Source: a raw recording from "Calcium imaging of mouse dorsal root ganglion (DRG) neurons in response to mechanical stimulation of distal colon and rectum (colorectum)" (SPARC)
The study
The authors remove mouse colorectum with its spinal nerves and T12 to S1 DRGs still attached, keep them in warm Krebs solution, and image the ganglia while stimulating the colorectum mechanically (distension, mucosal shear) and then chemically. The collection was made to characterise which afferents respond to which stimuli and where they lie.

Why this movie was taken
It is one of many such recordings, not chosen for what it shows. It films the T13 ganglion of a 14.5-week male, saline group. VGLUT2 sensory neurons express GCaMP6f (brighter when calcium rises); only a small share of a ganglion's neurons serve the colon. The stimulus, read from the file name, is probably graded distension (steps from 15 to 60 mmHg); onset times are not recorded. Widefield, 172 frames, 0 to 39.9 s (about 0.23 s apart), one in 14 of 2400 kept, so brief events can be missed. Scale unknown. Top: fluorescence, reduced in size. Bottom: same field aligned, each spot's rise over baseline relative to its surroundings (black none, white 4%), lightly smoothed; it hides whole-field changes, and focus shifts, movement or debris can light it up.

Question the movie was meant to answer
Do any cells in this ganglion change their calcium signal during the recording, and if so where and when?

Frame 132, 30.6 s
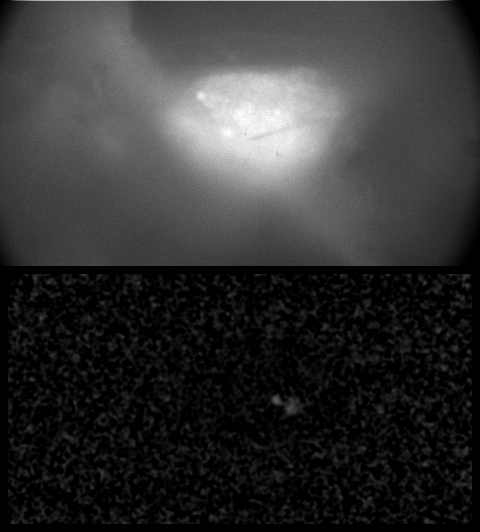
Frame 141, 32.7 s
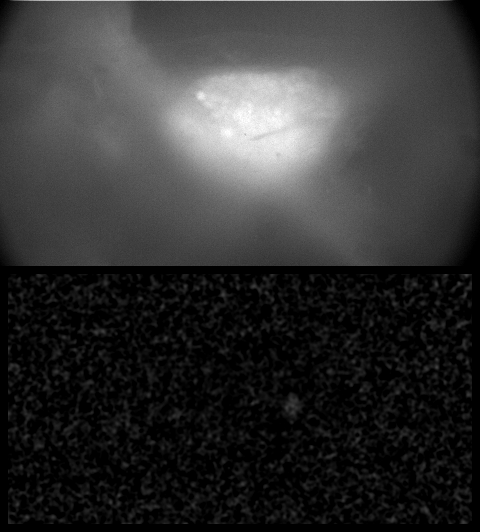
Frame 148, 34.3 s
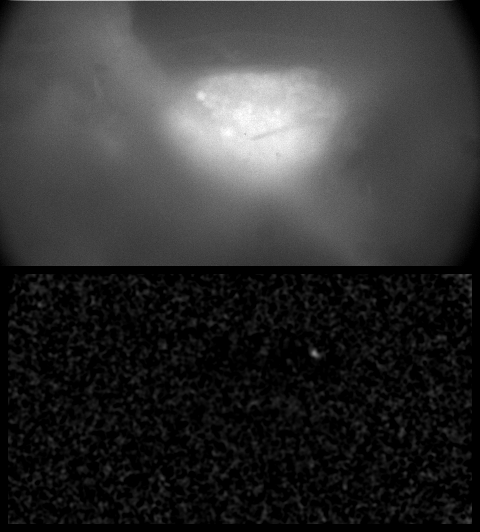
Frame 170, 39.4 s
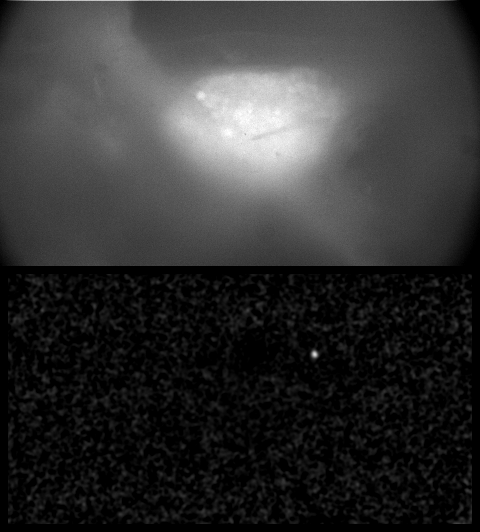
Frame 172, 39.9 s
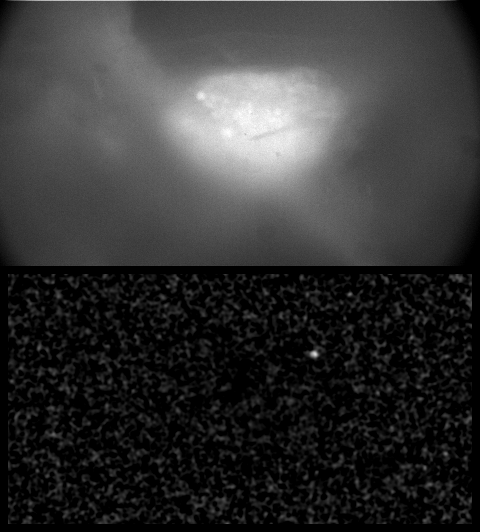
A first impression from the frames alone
One neuron loads calcium in steps and stays loaded, in a pathway reported to adapt faster. Frames: the spot emerges at about 33 s, pauses near 2% at 34.1 to 34.8 s, climbs to about 3.5% by 37 s, and is still above 3% at 39.9 s without moving. Knowledge: GCaMP6f would be expected to fade after a single burst, and splanchnic muscular afferents are reported to adapt faster than pelvic ones (PMC6288476). Inference: spiking probably continues with bouts of faster firing. This could be a slowly adapting splanchnic afferent, a spontaneously firing cell, or slow calcium clearance after release from stores. The earlier notes report that the same site also rose during mucosal shear, which makes spontaneous activity a serious rival.

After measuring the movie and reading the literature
One ganglion neuron brightens late, stays bright
One nerve cell in a mouse sensory ganglion brightens at about 33 s and stays bright to nearly the end of the film, most simply because it keeps firing; the reported steps cannot be told from noise, and what drives the cell is untested.

Three tests that the biology needs cannot be run: spikes were not recorded, stimulus times are not logged, and there is no unstimulated or nerve-blocked recording. The step test could be run and did not support the first reader. What follows is therefore about one cell in one event.

Seen: a small neuron-like spot near the upper right margin of the T13 ganglion is silent for 32 s, brightens over about 4 s and holds about 3.9% over its surroundings; 0 of 393 other positions exceeded 0.26%. The spot is compact, fixed and unsaturated; its surroundings do not share the rise, and movement and blur predict 0.02%.

Could processing have made it? The rise is in the deposited top panel, measured without temporal smoothing, so the bottom panel's normalisation did not create it. Keeping one frame in 14 cannot make a 6-s plateau but hides single transients. The bottom panel's temporal smoothing can make the apparent steps: a smooth ramp plus noise gives as flat a pause in 24% of simulations, with low power to detect a true one, and one ramp fits better than two. Widefield signal from above or below the focal plane could contribute.

Against 'stays loaded': the last three frames dip to 2.8-3.7%, and the plateau scatters more than baseline noise. The signal is held until about 39.35 s, not certainly to the end.

Inferred: continued firing. In 1 of 1 other recording of this cell (shear) the signal falls with a time constant of 1.33 s, 0.79-1.62 s across 12 fit choices, near the source group's 1.31-s single-spike transient duration. A cell that clears this fast needs calcium input to about 39.35 s; stopping at 36.6 s would need a time constant above about 21 s. Clearance may differ between recordings, and repeated store release is untested.

Untested: the drive. Stretch-like displacement blocks are clear in 1 of 4 distension movies, partial in another, and not resolved in this one. If the schedule were shared, the cell would start late in the last step and outlast it. That cannot separate a distension afferent from ongoing activity, or show that the cell serves the colon.

The contrast with faster-adapting splanchnic afferents does not apply, because the cell's class is unknown. Nearest is PMC7991386, which already reports distension signals merging into summed GCaMP6f responses; what is left is one more example. Sustained signals are not peculiar to it: 4 of 10 bright cells rechecked stayed above half-maximum for 6 s or more, all in L6 and T12, none in the six from L1 and T13. Ordinary, real, and unexplained only in its timing.

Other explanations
Cause of the plateau: continued firing about 80%; slow clearance or store release about 17% (slow clearance disfavoured by 1 of 1 shear decay; store release untested); focus, motion, debris or bleaching under 3%.
Drive of the firing, if firing: (1) distension-evoked, either slowly adapting, high-threshold or afterdischarge, about 45%; (2) ongoing, contraction-driven or another organ's afferent, about 55%. Evidence is weak both ways. Displacement blocks near 8-13, 15-21, 22.5-28 and 30-35 s are clear in 1 of 4 distension movies (L6, template R2 0.51, though the template was drawn from it), partial in a second (L1, 0.39 at a -1 s shift), and absent in S1 (0.06) and in the main movie (0.13). If T13 shared that schedule the cell begins 2-3 s into the last step and outlasts it by 4-5 s; the main movie cannot confirm it. In shear the cell stops as rhythmic tissue motion starts at about 14 s, but that motion may not mark flow. Activity in both stimulus files fits either a muscular-mucosal afferent or a spontaneously active cell; against the former, the source class requires a response at all four pressures and this cell is silent until about 32 s.
(3) Steps as bouts of faster firing: not supported, low power.

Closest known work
Nearest: PMC7991386 (opened): same preparation, indicator, stimuli and ganglion level, and already reports merged, summed signals during distension. Left as new: only that this one T13 cell's signal lasts about 6 s to nearly the end of the file, with unknown stimulus timing; no new principle. PMC6513768 (opened, passages): same group, lumbosacral DRGs; signal returns in 1-2 s and accumulated fluorescence is a proxy for rate. PMC6288476 (opened, passages): pelvic muscular afferents adapt more slowly than splanchnic muscular ones, which are about 10% of splanchnic mechanosensitive afferents; this cell's class is unknown, so the contrast does not apply. PMC6971316 (opened, passages): whole lumbar splanchnic nerve discharges throughout a 60-s distension at 80 mmHg; multiunit. PMC11017743 (opened, passages): spontaneous DRG activity proved by lidocaine block, GCaMP6s, inflamed L4; the control missing here.

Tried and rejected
Stimulus timing from the white top-edge strip: nearly the same sigmoid at 11-17 s in both T13 movies, so unusable. L6 displacement template in the main movie: weak. S1 movie: too much motion; its block-like spots may be dust. Step test: underpowered. First local-shift tracker gave near-flat output and was replaced by gradient regression. Bottom-panel durations for L6 (13 s) and T12 (19 s) cells from a check were withdrawn: the panel clips at white and adds up separate epochs; raw longest runs are 6.2 and 12.3 s.

